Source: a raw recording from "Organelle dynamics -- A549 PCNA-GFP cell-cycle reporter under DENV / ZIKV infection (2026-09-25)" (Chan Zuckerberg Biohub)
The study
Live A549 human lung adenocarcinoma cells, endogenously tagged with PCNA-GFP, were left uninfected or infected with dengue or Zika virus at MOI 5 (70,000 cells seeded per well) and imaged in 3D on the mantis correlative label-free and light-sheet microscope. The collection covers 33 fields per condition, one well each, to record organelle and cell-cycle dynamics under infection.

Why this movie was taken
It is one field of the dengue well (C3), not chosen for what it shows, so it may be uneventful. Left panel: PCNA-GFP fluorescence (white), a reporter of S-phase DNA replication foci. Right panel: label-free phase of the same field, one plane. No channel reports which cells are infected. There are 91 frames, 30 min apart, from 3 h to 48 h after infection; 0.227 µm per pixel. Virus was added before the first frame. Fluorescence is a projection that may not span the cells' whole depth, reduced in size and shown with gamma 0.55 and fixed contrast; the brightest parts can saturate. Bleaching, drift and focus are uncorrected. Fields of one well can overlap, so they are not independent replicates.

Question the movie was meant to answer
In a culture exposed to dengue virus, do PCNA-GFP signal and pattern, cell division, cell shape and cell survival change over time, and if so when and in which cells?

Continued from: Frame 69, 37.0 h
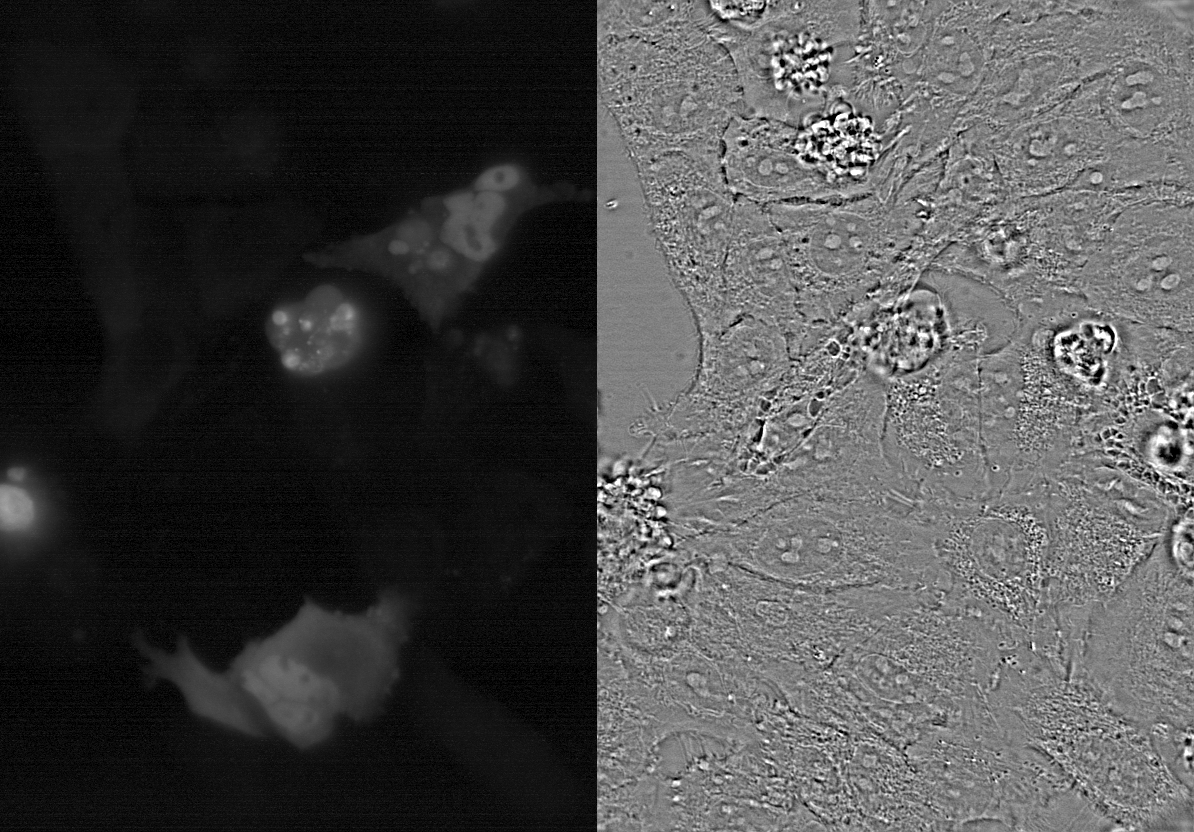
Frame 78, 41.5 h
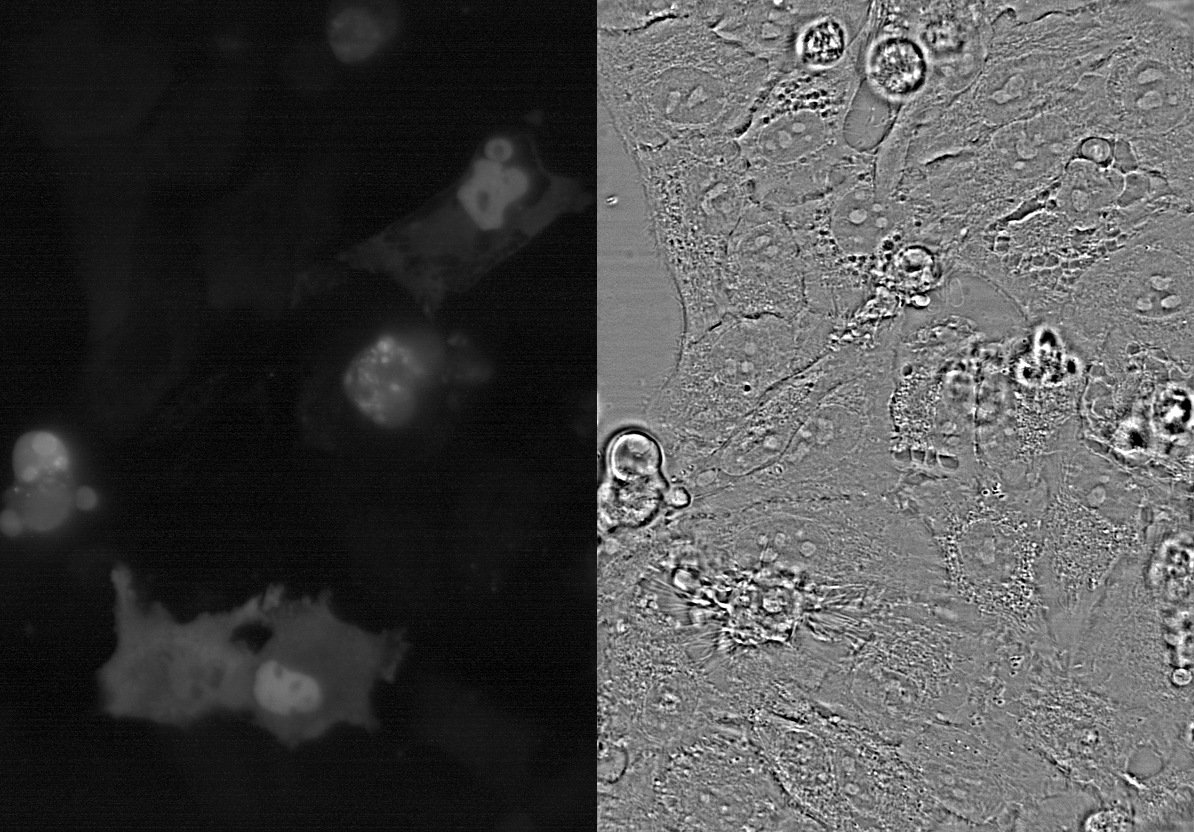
One of the two cells from the 30.5 h division loses its nuclear store of PCNA. Its nucleus is lobed and nearly three times as bright as the cell at 41.0 h, but by 41.5 h PCNA is nearly even across the cell, while its sister keeps a clear, focus-free nucleus with nucleolar shadows. The cell stays spread and showed no replication foci in these frames, so rupture of a misshapen nuclear envelope is likelier than mitosis, though early death is possible. Next to it, a granular body contracts onto radial fibers, its fate unresolved.

The G2 cell that was blebbing at 37.0 h breaks into PCNA-filled balls by 38.5 h, confirming apoptosis, then swells into smooth blebs. The two upper-sheet bodies become round and never respread, favoring death.

The lobed sibling remains focus-free about 21.5 h after division, and vacuoles now crowd its cytoplasm, suggesting stress. Division continues: a lower-right cell with faint, diffuse PCNA is round at 39.0 h, forms two joined round bodies at 39.5 h and has flattened by 40.0 h, so cytokinesis still works in some cells.

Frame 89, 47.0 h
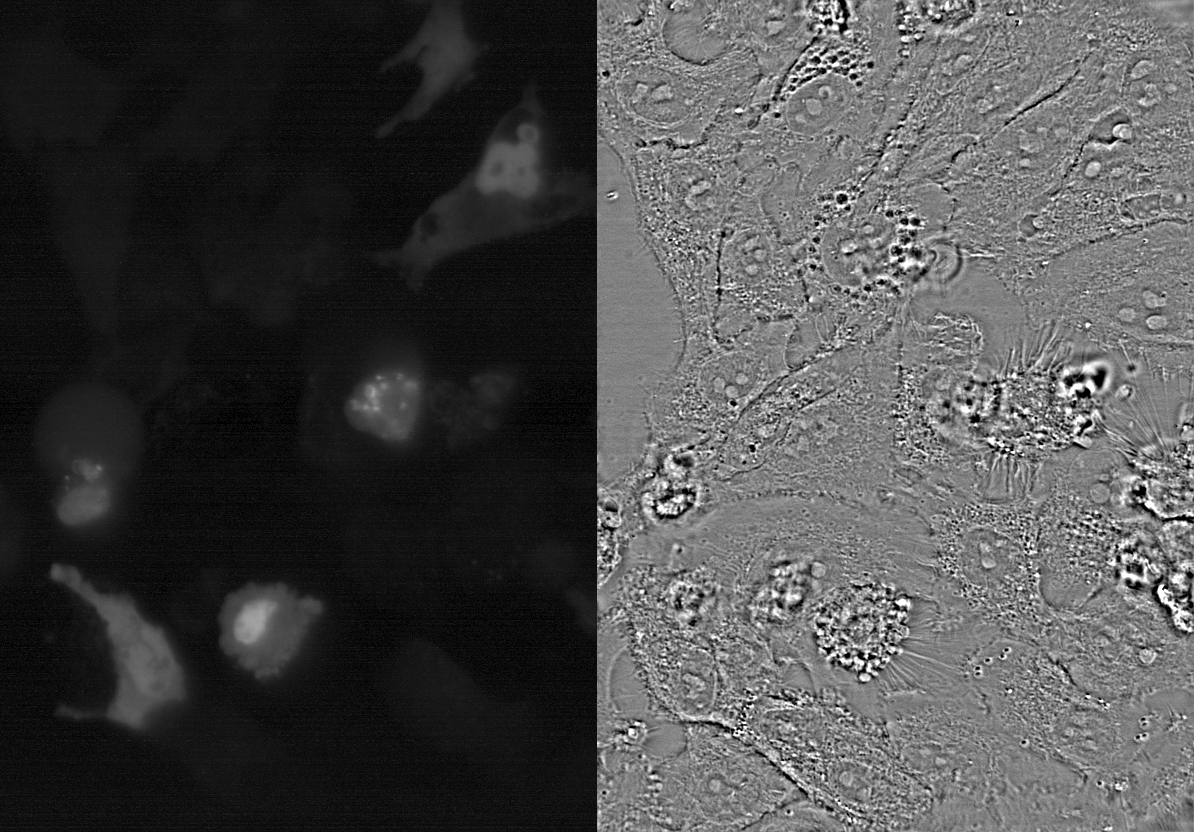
Apoptosis now appears to reach the intact sister from the 30.5 h division. Its nucleus stays large and focus-free through 46.0 h; by 47.0 h the cell has contracted and blebbed on retraction fibers, with PCNA packed into a smaller, distorted nucleus. Mitosis would have dispersed that PCNA, so early death in G1 or arrest is likelier, though the outcome is not yet visible.

The other sister, which looked nearly even at 41.5 h, shows a faint nucleus with nucleolar shadows from 43.5 h. Partial resealing and re-import after envelope rupture would fit, and mitosis does not. It narrows and pulls away from its sister.

The former G2 cell's fragments merge, then a large, dim balloon appears by 46.0 h, consistent with membrane failure in secondary necrosis. The granular body of 41.5 h never respreads, favoring death. Other cells contract on the right, fates unresolved.

The lobed sibling survives focus-free about 27 h after division, its vacuoles less evident. No intact nucleus shows clear replication foci. Dengue injury remains plausible but unproven.

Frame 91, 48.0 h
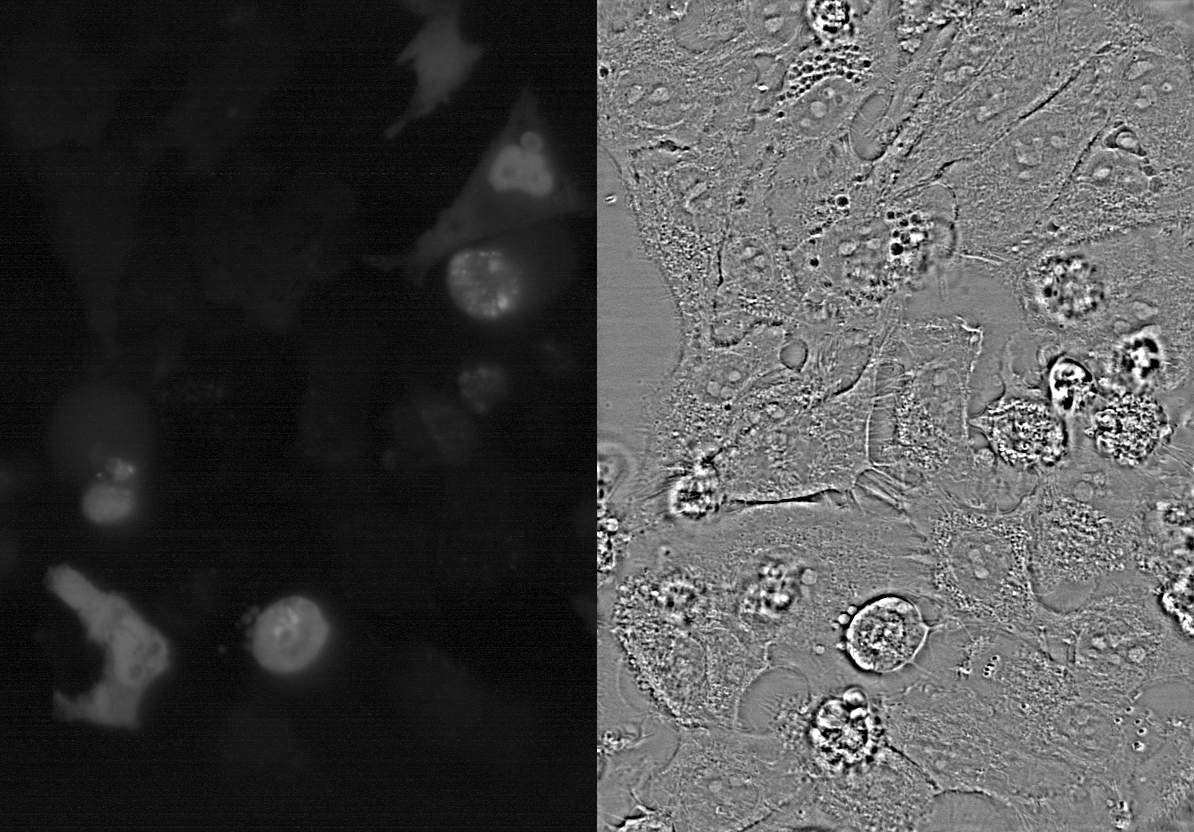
The intact sister from the 30.5 h division dies by apoptosis, confirming the 47.0 h suspicion. Its PCNA-filled nucleus breaks into several bright, partly ring-like bodies by 47.5 h. By 48.0 h the cell is round and smooth-edged with small blebs on one side, and PCNA is nearly even through it, probably leaking from nuclear fragments whose envelopes are failing. The other sister stays spread with a ragged outline and only a faint nucleus with nucleolar shadows, so its nuclear PCNA store has barely recovered.

A neighbour with little PCNA-GFP, flat at 47.0 h, contracts and blebs by 48.0 h, probably also dying. Two right-hand cells round up, their fates open. A speckled corpse shifts to a new place in the sheet as cells beneath it contract; its specks are debris, not replication foci.

The lobed sibling survives focus-free 28 h after division, and many neighbours remain flat. Overall, early cycling gave way to deaths that began at about 15 h and accumulated from 22 h onward. Without an infection marker, dengue remains a plausible but unproven cause for any one cell.

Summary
These A549 cells cycled, then many PCNA-positive cells stopped replicating or died. PCNA gathers at replication sites in S phase, is released into the nucleoplasm in G2, spreads through the cell at mitosis and returns to daughter nuclei. The movie shows this sequence repeatedly. The central cell moved from dense speckles to late clusters, lost its foci by 10.0 h, rounded at 11.5 h and divided by 12.0 h. Four daughters of the 6.5 and 12.0 h divisions began replicating after about 3.5–6 h.

Death first appeared around 15–17 h in a cell with little PCNA-GFP. A cell with S-phase foci began blebbing at 22.0 h, and deaths accumulated from then on, reaching other PCNA-positive cells at 26.0, 28.5, 29.5, 37.0 and 47.0 h. They struck replicating, G2-like and focus-free cells. Nuclei broke into PCNA-filled balls that later dimmed, probably as membranes failed. Daughters of the 20.0 and 30.5 h divisions never showed foci. The last clear replication ended near 33.5 h. At 48 h, corpses lay among many flat cells.

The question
The movie answers partly. PCNA pattern, division, shape and survival all changed. Replication and mitosis were frequent until about 24 h (3.0, 10.5 and 19.5 h frames). Division continued at 30.0–30.5 h and 39.0–39.5 h while deaths accumulated (31.5 and 48.0 h frames). Vacuoles appeared from 27.0 h. No intact nucleus showed clear foci by 47 h.

Other fields of the collection sharpen this. In three uninfected fields, replication foci and division continued to 46–48 h, total PCNA-GFP rose about 1.6- to 2.2-fold, and in the frames viewed only one or two PCNA-positive cells died, after about 41 h. Here the total fell by about 40%, and in two more dengue fields most PCNA-positive cells were dead by about 40 h. Bleaching, illumination or crowding alone are therefore unlikely explanations. The link to dengue exposure is good but rests on one well per condition. Single deaths cannot be assigned to infection, since infected cells are unmarked. In other work with dengue-2 at MOI 5, all A549 cells were infected at 28 h with little visible death (PMC3966871), and about 16% were dead at 48 h (PMC3817122).

S phase itself was not clearly slowed: spans of about 12–17 h here compare with about 13–16 h in control nuclei.

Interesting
1. Later daughters failed to start S phase. Four born by 12.0 h did so within about 6 h; four born at 20.0 or 30.5 h never showed foci, one through 28 h. G1 arrest is possible, and infected A549 cells contain less CDK4 and CDK2 (PMC3966871). Yet some late-born control daughters also stayed focus-free for 18–25 h, while others entered S after 6–7 h, so crowding or age of the culture may contribute. The pattern is clear, its cause uncertain. Test p21, CDK2 activity and EdU uptake with infection staining.

2. One spread daughter lost its nuclear PCNA within 30 min at 41.5 h and barely recovered. Envelope rupture could explain this; lamin B1 falls in dengue-infected A549 cells (PMC3966871). Lobing alone is a poor sign of damage: the 6.5 h daughters and a control pair were lobed and still replicated. Confidence in the loss is high, in rupture low. Image lamin, an NLS reporter and cGAS.

3. Three replicating nuclei briefly became nearly smooth in the middle of S phase, at 17.5–19.0, 22.0–24.0 and 28.0–28.5 h, then regained foci while other nuclei stayed textured. Two control nuclei followed through most of S phase never became so smooth. A pause in origin firing, foci too fine to resolve, or a change of height could explain this. Confidence is low. Use EdU pulses, checkpoint markers and full-depth imaging.

Vacuolation is not specific: vacuolated cells also occur in an uninfected field.

